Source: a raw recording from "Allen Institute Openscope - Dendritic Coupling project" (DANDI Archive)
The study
Two depths of a visual cortical area are imaged at once in awake, head-fixed mice, to ask whether coupling between apical dendrites and cell bodies depends on how well visual input matches predictions. Mice were habituated to Gabor-patch sequences and natural movies, whose patterns were violated in later sessions.

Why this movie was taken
It is one excerpt of many sessions, not chosen for its content, so it may be uneventful. Female mouse 655580 (Rbp4-Cre;Camk2a-tTA;Ai93, 109 days), lateromedial visual area, GCaMP6f in layer 5 pyramidal neurons (brighter when calcium rises with activity). Left: nominal 17 µm, aimed at apical dendrites; right: nominal 355 µm, aimed at cell bodies. A bright cell can ghost at the same spot in the other panel. Clip 0 to 50.12 s, 160 frames, about 0.32 s apart, each averaging 3 raw frames (9.5 Hz); motion-corrected and denoised by the authors; fixed contrast set separately per panel, gamma 0.7; scale not recorded. Gabor sequences (four 0.3 s images, 0.3 s blank, every 1.5 s) run throughout; pattern-violating ones at 7.9 to 12.1, 34.9 to 37.6 and 49.9 to 50.1 s. Running was recorded only about 20 to 27.5 s (3 to 4 cm/s).

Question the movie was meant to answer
Does activity in either plane change with regular or violating sequences or running, and how do the two planes relate in time?

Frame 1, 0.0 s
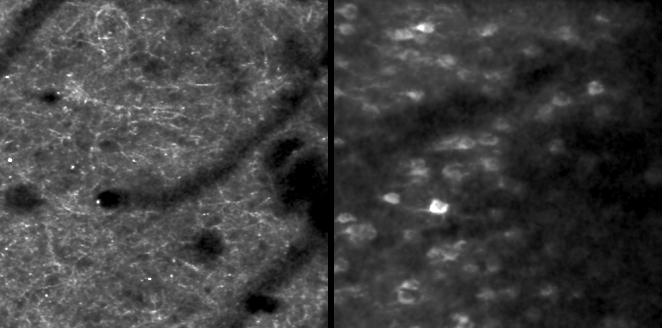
Layer 5 pyramidal neurons link two levels of the lateromedial visual cortex. Their cell bodies lie deep, and their apical dendrites climb to branch as tufts near the surface. In other work, somata receive strong feedforward and local input while tufts collect much of the feedback, and back-propagating spikes or dendritic calcium spikes can couple the two. The experiment asks whether that coupling shifts when a learned Gabor sequence is violated.

GCaMP6f fills a dense mesh of fine processes in the superficial plane, consistent with apical tuft branches cut into short segments and bright points, so one branch cannot be assigned to one soma here. Blood vessels exclude the indicator and cross this mesh as dark channels and round profiles; overlying vessels probably also shade the dim parts of the deep plane. There, many somata appear as rings because the indicator is largely kept out of the nucleus. One soma, with a thin process leaving it, far outshines its neighbours; it may be firing, or simply express more indicator or hold high resting calcium.

The mouse is stationary and seeing regular sequences. Most somata are dim, suggesting sparse activity, but one frame gives only a baseline, with no evidence yet of responses or coupling.

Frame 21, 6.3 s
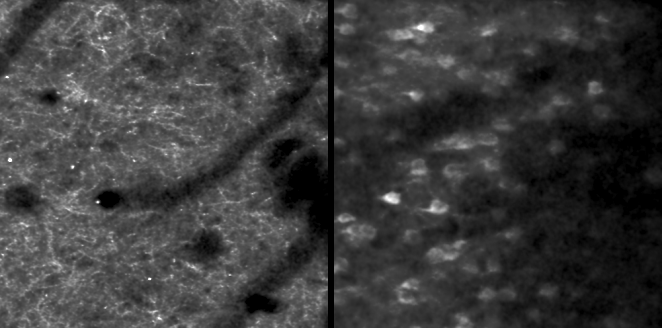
Layer 5 neurons are firing sparsely and at different times under regular sequences, rather than brightening as a population. The soma that stood out at the start loses much of its GCaMP6f signal within a second and stays lower, so its earlier brightness was largely a calcium transient, probably the end of a spike burst. A distant soma peaks near 0.3 s and fades by 2.2 s. The first cell's neighbour brightens modestly at 3.2 s, then flares to about twice its resting signal at 5.7 s and is already decaying at 6.3 s, so it fired a second, larger burst. A faint soma beside the vessel shadow shows briefly at 5.4 s.

In the tuft plane, several roughly parallel dendritic segments and a separate patch brighten at 2.2 s, peak at 2.5 s and are nearly gone by 3.2 s, while most of the mesh stays steady. A soma cut by the deep plane's edge peaks at 2.8 s, one frame later, and the first cell's neighbour is rising then too. Either could be related, but neither is traced to these branches and somata outside the plane are as likely. The asynchronous cells give no clear sign of locking to the 1.5 s sequence.

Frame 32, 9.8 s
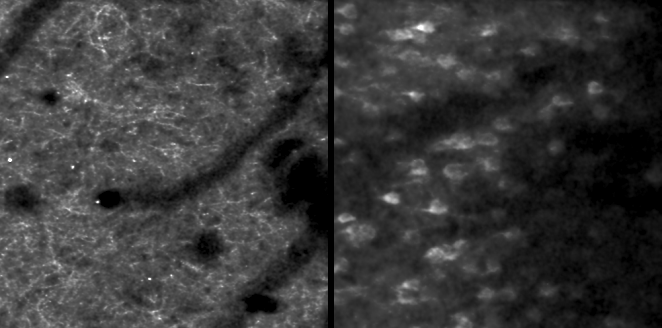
Two layer 5 neurons fire briefly and nearly together just after the violating sequences begin at 7.9 s, while most of the population stays sparse. The soma above the ring-shaped cluster at the edge of the deep plane is brighter by 8.2 s, peaks at 8.5 s and is almost back to baseline by 9.1 s. That quick fall fits a short spike burst, since GCaMP6f clears within a few hundred milliseconds. The faint soma beside the vessel shadow rises and fades with it, at the same spot as the cell seen at 5.4 s, so it does not need a violation to fire.

The previously active bright soma gradually dims, as its calcium probably returns toward rest. Tufts show no clear matching event, though sparse branches of these cells could be missed or lie outside the plane. In a related Gabor-sequence design only the fourth image, 0.9 s in, breaks the pattern [PMC10860604]. If that holds here, both cells fire before the first unexpected image, which favours an ordinary image response or spontaneous firing over a violation response.

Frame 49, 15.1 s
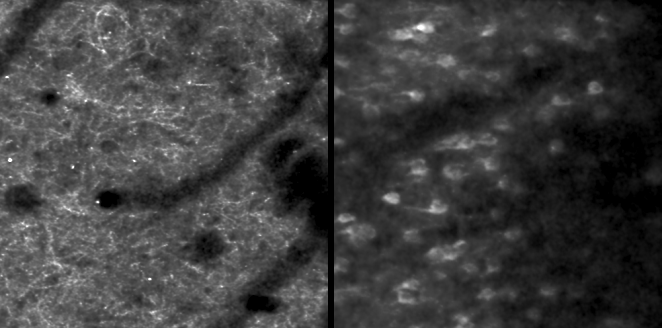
One layer 5 neuron fires again late in the violating block, while the rest of the population stays sparse. The soma beside the vessel shadow rises at 11.0 s, peaks at 11.3 s and is near baseline by 12.0 s, consistent with a short spike burst. It lies where transients were seen at 5.4 and 8.5 s, so one cell has now fired in both regular and violating sequences. All three peaks fall about 0.45 to 0.6 s into a 1.5 s sequence, which could mean it responds to one of the middle images, though three events could agree by chance.

After regular sequences resume at 12.1 s, there is no population-wide shift in either plane. The thin process running from one bright soma toward its neighbour looks sharper from about 13 s, but its signal is no higher than at the start, so focus explains this better than calcium.

In the tuft plane, one short dendritic segment brightens at 15.1 s as many fine processes across the mesh also brighten slightly, and a faint deep soma rises weakly. The segment rises more than its surroundings, so it may hold a local event, but a small change in focus or a diffuse calcium rise contributes.

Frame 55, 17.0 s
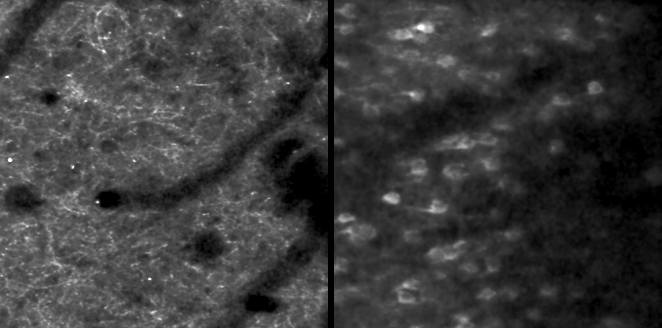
The layer 5 population stays sparse and the dendritic event that began near 15.1 s dies away, with no sign of a broader response to the regular sequences. In the tuft plane, the short segment is still bright at 15.4 s, falls by 15.8 s and then fades slowly. The whole mesh is a few per cent brighter from 15.1 to about 16.7 s and drops back at 17.0 s, so a slow change of focus or a diffuse calcium rise accompanies it. The segment's early peak stands above that change and fits a brief calcium transient; its later glow does not separate from the mesh.

A soma near the edge of the deep plane fires briefly at 15.8 to 16.1 s and is back at baseline by 16.4 s, a short burst with no clear partner among the tufts. The faint deep soma that rose weakly at 15.1 s had already faded by 15.8 s. One weak coincidence without a traceable connection cannot show coupling. Most other somata, including the two bright ones joined by the thin process, change little, so their steady signal probably reflects indicator level or resting calcium more than new bursts.

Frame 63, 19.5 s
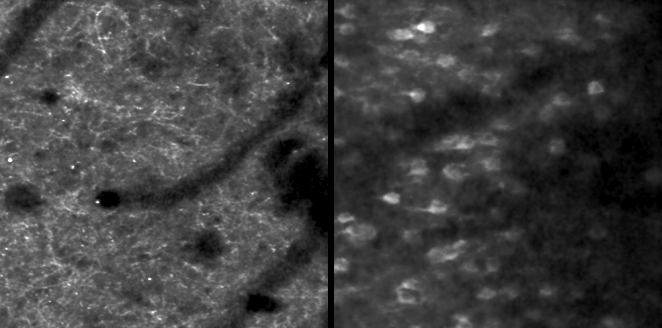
Two layer 5 neurons fire one after the other under regular sequences, so large somatic transients occur here without any violation. In the cluster along the vessel shadow, one small part brightens at 18.0 s, is weaker at 18.3 s and blends back in by 18.6 s, fitting a brief burst in one cell or an adjoining process. At 18.6 s, the previously dimmer member of the bright pair at the top of the deep plane flares while its partner stays steady. It has nearly returned to baseline by 19.2 s, so this was probably a short, intense burst rather than sustained firing.

The tuft mesh shows no clear matching event, and no ghost of the flare. The burst may not have invaded the tuft strongly, or this cell's branches may lie outside the plane. Both events precede the recorded running, and their separation suggests individual rather than population-wide firing.

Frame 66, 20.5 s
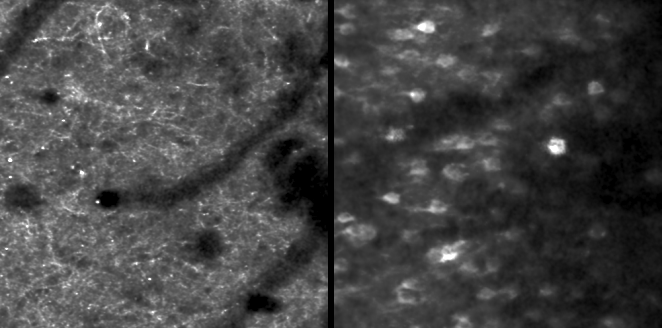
Several layer 5 neurons and tuft branches become active together as running begins, the most widespread joint brightening so far. An isolated soma, dim at 19.9 s, rises by 20.2 s and is intense at 20.5 s, as expected if calcium accumulates over a spike burst. One cell in the lower elongated cluster follows the same course, and the soma beside the vessel shadow fires again where it did before, once more about 0.6 s into a sequence. The brighter soma of the top pair has been raised since 19.9 s, and the deep plane as a whole begins to brighten.

In the tuft plane, a long thin branch, parts of the curved branch near it and a short upright segment brighten, mostly at 20.5 s, over a weaker, scattered rise in the mesh. Their thin shapes and positions do not match the active somata, so they are not ghosts. Back-propagating bursts or shared input to tufts could explain the overlap, but no branch can be traced to a soma, and 0.32 s sampling cannot say which compartment led.

Running or its arousal may have recruited these cells, but one onset during ongoing regular sequences cannot exclude chance, and movement may shift focus slightly.

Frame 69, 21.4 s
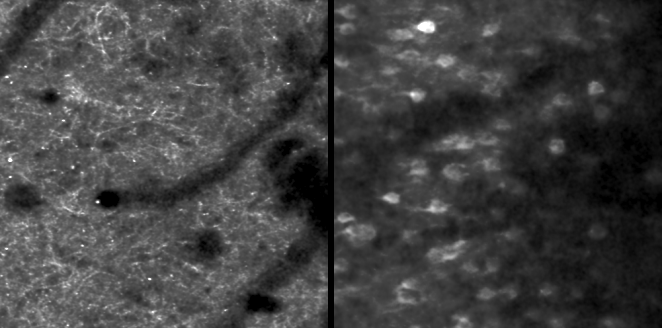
The burst of joint activity at running onset proves brief, but a broader rise in layer 5 persists as running continues. The isolated soma dims steadily from 20.5 s and is a faint ring by 21.4 s, and the soma beside the vessel shadow is nearly gone by 21.1 s, as expected once spike bursts stop and calcium is cleared. In the lower elongated cluster, the adjoining upper part brightens at 20.8 s as the first active part fades, so a neighbouring cell or process was probably recruited slightly later.

The long tuft branch drops sharply by 20.8 s, while the isolated soma still holds over half its rise. In other layer 5 neurons calcium signals are slower in somata than in dendrites [PMC6974354], so this does not show which compartment led.

The brighter soma of the top pair, raised since 19.9 s, climbs further by 21.4 s, probably from repeated firing. The deep plane as a whole also stays brighter than before running. Individual bursts therefore come and go over a sustained lift, which arousal could produce, although a small focus change with movement may add to it.

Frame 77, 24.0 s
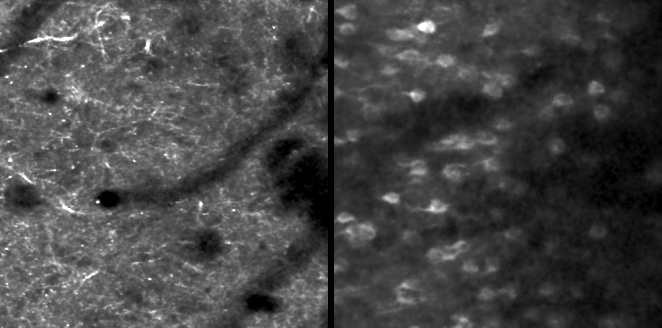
Layer 5 somata and tufts keep taking turns during running, ending in a strong event spread across many dendrites. At 22.1 to 22.4 s a small group of oblique tuft segments brightens for two frames, while a ring-shaped soma and another at the far edge fire with a similar time course. A soma beside the vessel shadow then peaks at 23.0 s and is fading by 23.6 s.

At 23.6 s a long branch and a short upright segment brighten, and by 24.0 s they are intense, joined by parts of the curved branch and scattered segments near the round vessel profiles. The long branch, upright segment and part of the curved branch overlap those active at 20.5 s, so the same dendrites have probably been recruited again. Their near-synchrony fits a dendritic calcium spike or bursts spreading through one tuft, or input shared by several.

Only weak somatic signals accompany this event. One faint soma near the edge of the deep plane rises at 23.6 and 24.0 s with the long branch, making it a candidate parent, but it did not brighten at 20.5 s. The isolated soma active at 20.5 s stays dim. The true parent may lie outside the plane, so this does not show dendrites acting independently.

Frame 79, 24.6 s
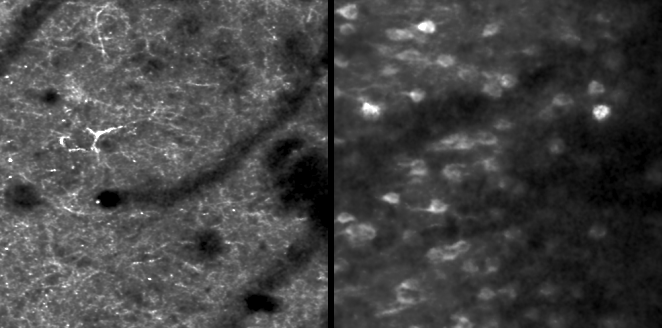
A second, separate set of tuft branches fires as the first shuts down, this time with somatic bursts alongside. The long branch and upright segment fall sharply by 24.3 s and are nearly at baseline by 24.6 s. Meanwhile a forked dendrite brightens at 24.3 s and is intense at 24.6 s, with nearby curved and straight segments. Its arms rise together through the branch point, fitting a dendritic calcium spike or somatic burst invading one tuft.

In the deep plane, one ring-shaped soma of a pair near the dim far side follows the same two-step rise. A barely visible soma at the vessel-shadow edge flares only at 24.6 s, while another brightens at 24.3 s and is already fading. Positions do not match across planes, so these are not ghosts.

The synchronous soma is a candidate parent, but no trunk is traced. Running continues while the active tufts change, arguing against uniform arousal-driven recruitment.

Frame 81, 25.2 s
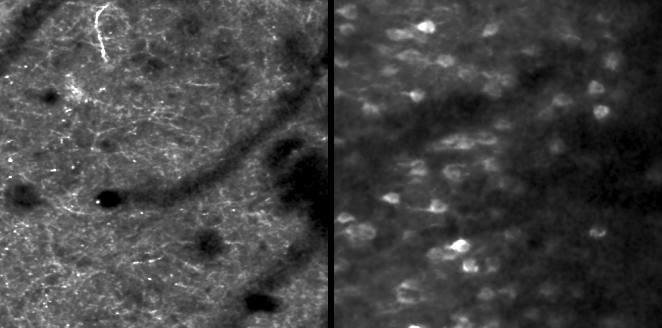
Activity moves on to a third tuft branch and a new set of layer 5 somata, so during running different neurons take turns. The forked dendrite has lost over half of its GCaMP6f rise by 24.9 s and blends into the mesh by 25.2 s. Its candidate parent, the ring-shaped soma, keeps about 70 per cent of its rise at 24.9 s and then dims. Slower calcium signals in somata than in dendrites, as found in other layer 5 neurons [PMC6974354], would explain that lag, but so would two unrelated cells.

As the fork fades, the long curved branch near the plane's edge brightens along its visible length at 24.9 s and stays bright, with several short pieces elsewhere, fitting a regenerative event or invading spikes rather than input to one spine. In the deep plane, a soma below the lower elongated cluster flares at 24.9 s. The cluster's upper cell, which brightened earlier at 20.8 s, barely rises then but is intense at 25.2 s.

The lower soma follows the branch's time course closely, but with so many cells firing in turn, chance overlap is likely and no trunk connects them.

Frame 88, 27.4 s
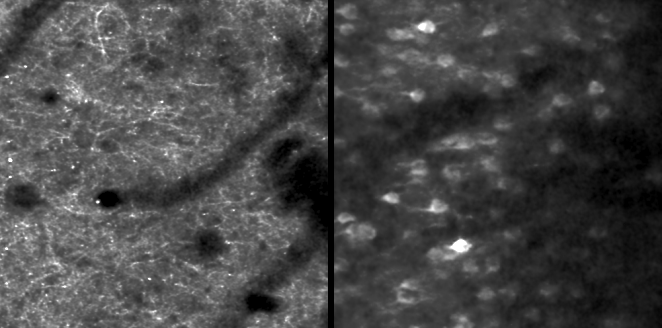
Layer 5 activity passes through one more tuft event and then narrows toward a repeatedly bursting neuron as the recorded running nears its end. At 25.5 s a broken row of tuft segments lights across the lower part of the plane, with a separate small patch elsewhere, and is gone within a frame or two. A soma in the vessel shadow peaks at the same moment. The patch lies close to that soma's lateral position, but it differs in shape and much brighter somata leave no soma-shaped ghost in the tuft plane, so crosstalk is unlikely; no trunk links them.

The upper cell of the lower elongated cluster is brightest at 25.8 s, has dropped by 26.5 to 26.8 s, recovers at 27.1 s and is intense at 27.4 s, so it fires separate bursts. The two peaks are about 1.6 s apart, close to the sequence period, but two peaks cannot show visual locking, and its 27.4 s burst has no clear tuft counterpart.

The long curved branch and the soma below the cluster both fall sharply by 25.5 s, so they share onset and decay and are a better candidate pair, though untraced. After about 26 s new transients thin out, but the deep plane stays brighter than before running, so some sustained effect remains.

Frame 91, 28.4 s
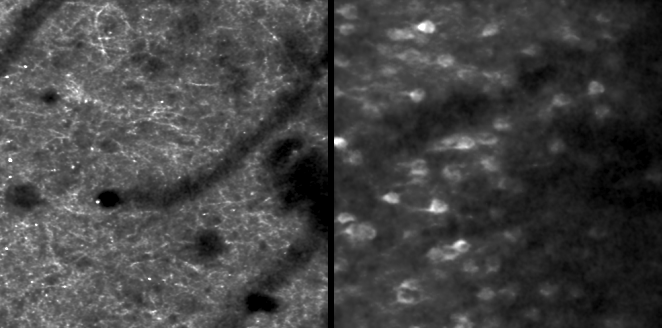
The repeatedly bursting layer 5 neuron falls quiet as recorded running stops at about 27.5 s, and other neurons fire within the next second. The upper cell of the lower elongated cluster loses much of its GCaMP6f signal by 27.7 s and keeps dimming. Its dark nucleus re-emerges within a brighter rim, as expected when cytoplasmic calcium is cleared without another large burst. It does not flare again by 28.4 s, but the next 1.6 s interval has not yet elapsed, so locking to the sequence remains untested.

The bright soma with the thin process rises modestly at 27.7 to 28.1 s and eases by 28.4 s. A soma cut by the near edge of the deep plane is barely visible at 27.7 s, rises at 28.1 s and is intense at 28.4 s, fitting a new spike burst, and a faint soma just below it brightens weakly too. The tuft mesh shows no clear matching event, though this edge cell's branches may lie outside the field.

The deep plane as a whole is still as bright as during running, so arousal probably outlasts movement, or speed averaged over 2.5 s misses its end. The edge cell's burst is therefore not clean evidence of activity at rest.

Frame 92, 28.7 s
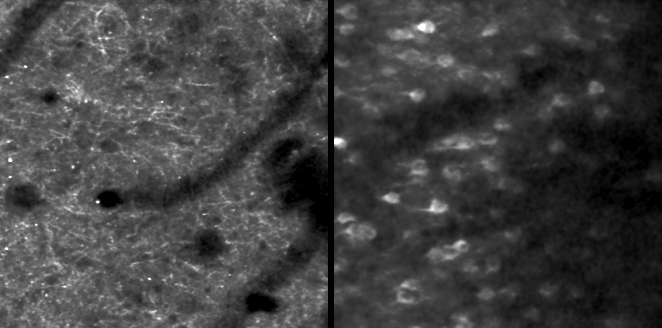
Two neighbouring layer 5 neurons at the near edge of the deep plane brightened together but now part ways, so their shared onset did not become a shared burst. The edge soma stays intense at 28.7 s, fitting continued spiking or a burst large enough that its calcium has not yet cleared, although display saturation could hide a small decline. The fainter soma just below it loses most of its ring of GCaMP6f signal within one frame, leaving a small patch. Only a few spikes were probably behind its transient. Brief common input could have started both, but one coincidence cannot show that.

The upper cell of the lower elongated cluster keeps dimming, consistent with calcium clearance without a new large burst. The tuft mesh shows no clear counterpart to the edge cell's firing, and most somata hold steady. With running over and regular sequences continuing, activity is again sparse and confined to individual cells.

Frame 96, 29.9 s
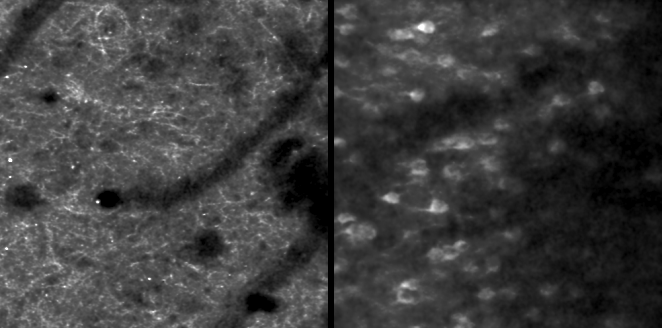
The layer 5 population settles into recovery, with calcium clearing from the two most recently active cells and no large new burst in either plane. The edge soma begins to dim at 29.0 s, drops further by 29.3 s and is only modestly bright by 29.9 s. Its steady decline after the 28.4 to 28.7 s peak fits one spike burst followed by GCaMP6f decay, rather than continued firing. The upper cell of the lower elongated cluster also keeps fading. A third burst at the earlier 1.6 s spacing would have come near 29.0 s, but none appears, so it does not fire strongly on every sequence, although unreliable or running-dependent visual responses remain possible.

The general glow that both planes had carried since running began drops away between 28.4 and 29.0 s, about a second after recorded running ends. A sustained arousal effect would behave this way, as would a small focus shift that reverses when the animal stops.

At 29.9 s, the upper part of the large ring-shaped profile below that cluster brightens slightly, perhaps the start of firing in an adjoining cell. The tuft mesh shows no clear event, so nothing new bears on coupling.

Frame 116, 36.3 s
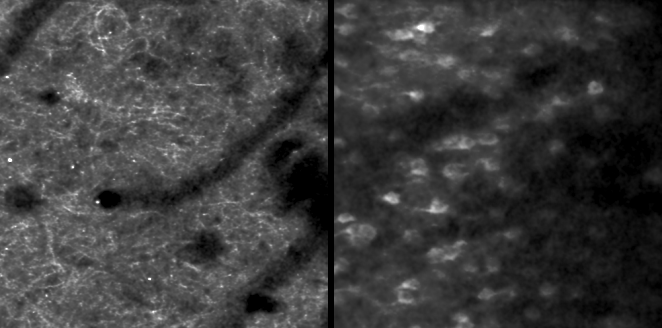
Layer 5 neurons fire sparsely through the last regular sequences and show no clear response as the second violating block begins at 34.9 s. One profile of the ring-shaped cluster near the deep plane's edge brightens at 32.8 s. The soma beside the vessel shadow is absent at 33.1 s, a patchy bright spot at 34.0 s and gone by 35.3 s, fitting a short burst, again about 0.6 s into a sequence. The dimmer member of the top pair then fires at 34.7 s and has faded by 35.3 s, so its rise begins just before the violating block. Ordinary sequences or spontaneous drive must suffice for all three. No soma flares between 35.3 and 36.3 s, although the fourth image of the first violating sequence, the pattern-breaking one in a related design [PMC10860604], would fall in that span.

The upper cell of the lower elongated cluster sinks back among its neighbours. The profile below it fades without flaring, giving little support for the possible start of firing noted at 29.9 s.

In the tuft plane, a thin straight dendrite near the far edge lights for about a frame at 31.2 s, with no clear somatic partner. The rest of the mesh is steady.

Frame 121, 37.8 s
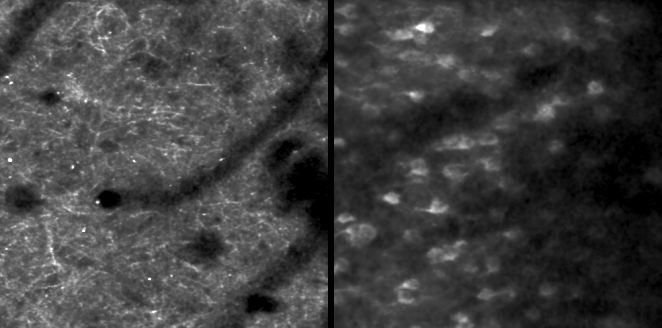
A few layer 5 neurons fire as the second violating block closes, while an upright tuft branch brightens at almost the same time. The soma cut by the edge of the deep plane, which burst after running, rises at 36.9 s and peaks at 37.2 s, with a weaker rise in the nearby ring-shaped cluster. A soma along the vessel shadow, beside the bright ring-shaped cell, is faint through 37.2 s, rises at 37.5 s and is clearly brighter at 37.8 s. If the fourth image is the violating one, as in a related design [PMC10860604], it appears at about 37.3 s, so only this second cell has the right timing for a response. The number of active cells is no higher than during regular sequences at rest, so one such cell cannot be assigned to the violation.

In the tuft plane, a few compact points brighten by 37.5 s, probably small dendritic processes or branches cut crosswise. The upright branch then lights along its length at 37.8 s; its quick rise amid a nearly steady mesh favours calcium entry. Positions do not match, so ghosting is unlikely. Back-propagation could link soma and branch, but no trunk connects them and the overlap may be chance.

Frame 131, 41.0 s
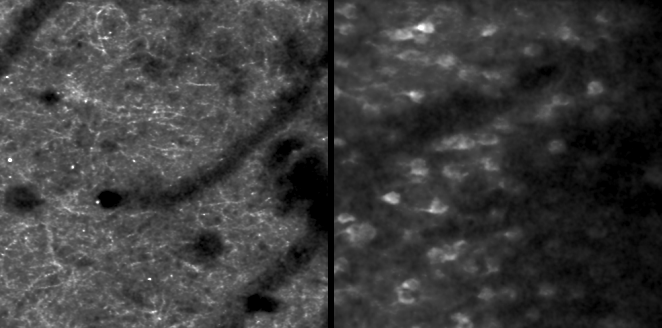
Calcium clears from the neuron and tuft branch that were active as the violating block closed, and regular sequences resume without a population-wide response. The soma along the vessel shadow, bright at 37.8 s, is clearly weaker by 38.5 s and near baseline by 39.4 s, fitting one short burst. The upright tuft branch also dims by 38.5 s and then blends toward the surrounding mesh. Their roughly shared time course makes them a candidate pair, but they remain untraced.

Other layer 5 cells fire briefly in their place. At 38.5 s the small soma beside the vessel shadow appears, together with a faint patch beside a ring-shaped cell below it; both have mostly faded by 38.8 s. This is the sixth transient at that spot, and all six peak between 0.45 and 0.65 s into a 1.5 s sequence, in both regular and violating blocks. The cell probably responds, unreliably, to a middle image of the sequence.

The compact bright soma above the shadow brightens at 38.8 s, peaks at 39.1 s and eases by 40.0 s, suggesting a modest burst on a high resting signal, and a soma at the lower edge flashes at 39.4 s. None has an obvious tuft counterpart. By 41.0 s both planes are quiet.

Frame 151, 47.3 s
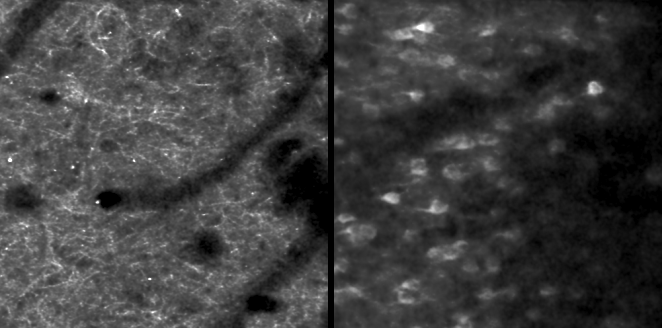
Layer 5 neurons and tuft branches fire strongly but at separate moments, all while the mouse is stationary and seeing regular sequences. An edge soma flashes at 41.6 s, and the soma along the vessel shadow that was active as the violating block closed fires again at 42.2 s, so it does not need a violation. One of the two somata joined by the thin process flares at 44.4 to 44.8 s and is already decaying at 45.1 s, when the brighter member of the top pair peaks. They fire one after the other, and the vessel-shadow soma fires once more at 45.4 to 45.7 s.

At 46.0 s several short branches across one part of the tuft plane are intense together, still bright at 46.3 s and largely gone by 46.6 s. They are different dendrites from those active at 20.5 and 24.0 s, with almost no overlap, so another tuft, or another group of tufts, has been recruited without running. A dendritic spike or invading burst is plausible. No soma shares their time course, so the parent may lie outside the deep plane.

An isolated soma beyond the vessel shadow rises at 46.6 s, peaks at 47.0 s and is still bright at 47.3 s, when one small, distant tuft segment lights. Their overlap alone does not link them.

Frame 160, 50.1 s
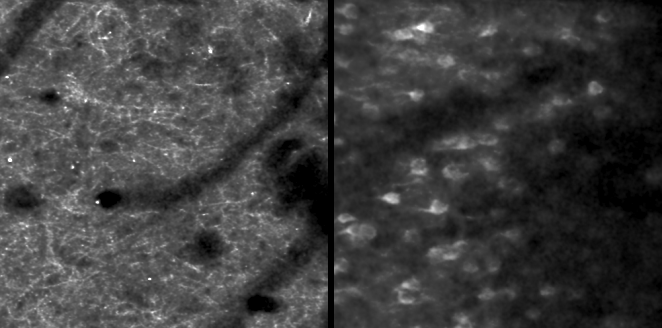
Calcium clears from the isolated layer 5 soma beyond the vessel shadow, a few cells fire weakly, and two small tuft structures light just as the clip ends. The isolated soma has dimmed by 47.9 s and settles to a steady ring, fitting one short burst. The distant tuft segment has also faded, but similar decay alone does not link them. One of the two somata joined by the thin process brightens again modestly at 48.2 s, well below its earlier burst.

At 50.1 s, a short dendritic segment near the far edge of the tuft plane and a separate compact point are newly bright amid a steady mesh, favouring calcium entry over a focus shift. Only a faint soma near the edge of the deep plane appears with them, at a different position. The third violating block began about 0.2 s earlier. If its fourth image is the violating one, as in a related design [PMC10860604], no violation has yet been shown, so these events are ordinary or spontaneous, and the clip ends before any decay.

Across the clip, activity at rest stays sparse and individual, with no consistent response to violations, while running coincides with far more frequent events. Tuft and soma events sometimes overlap, but coupling remains unproven.

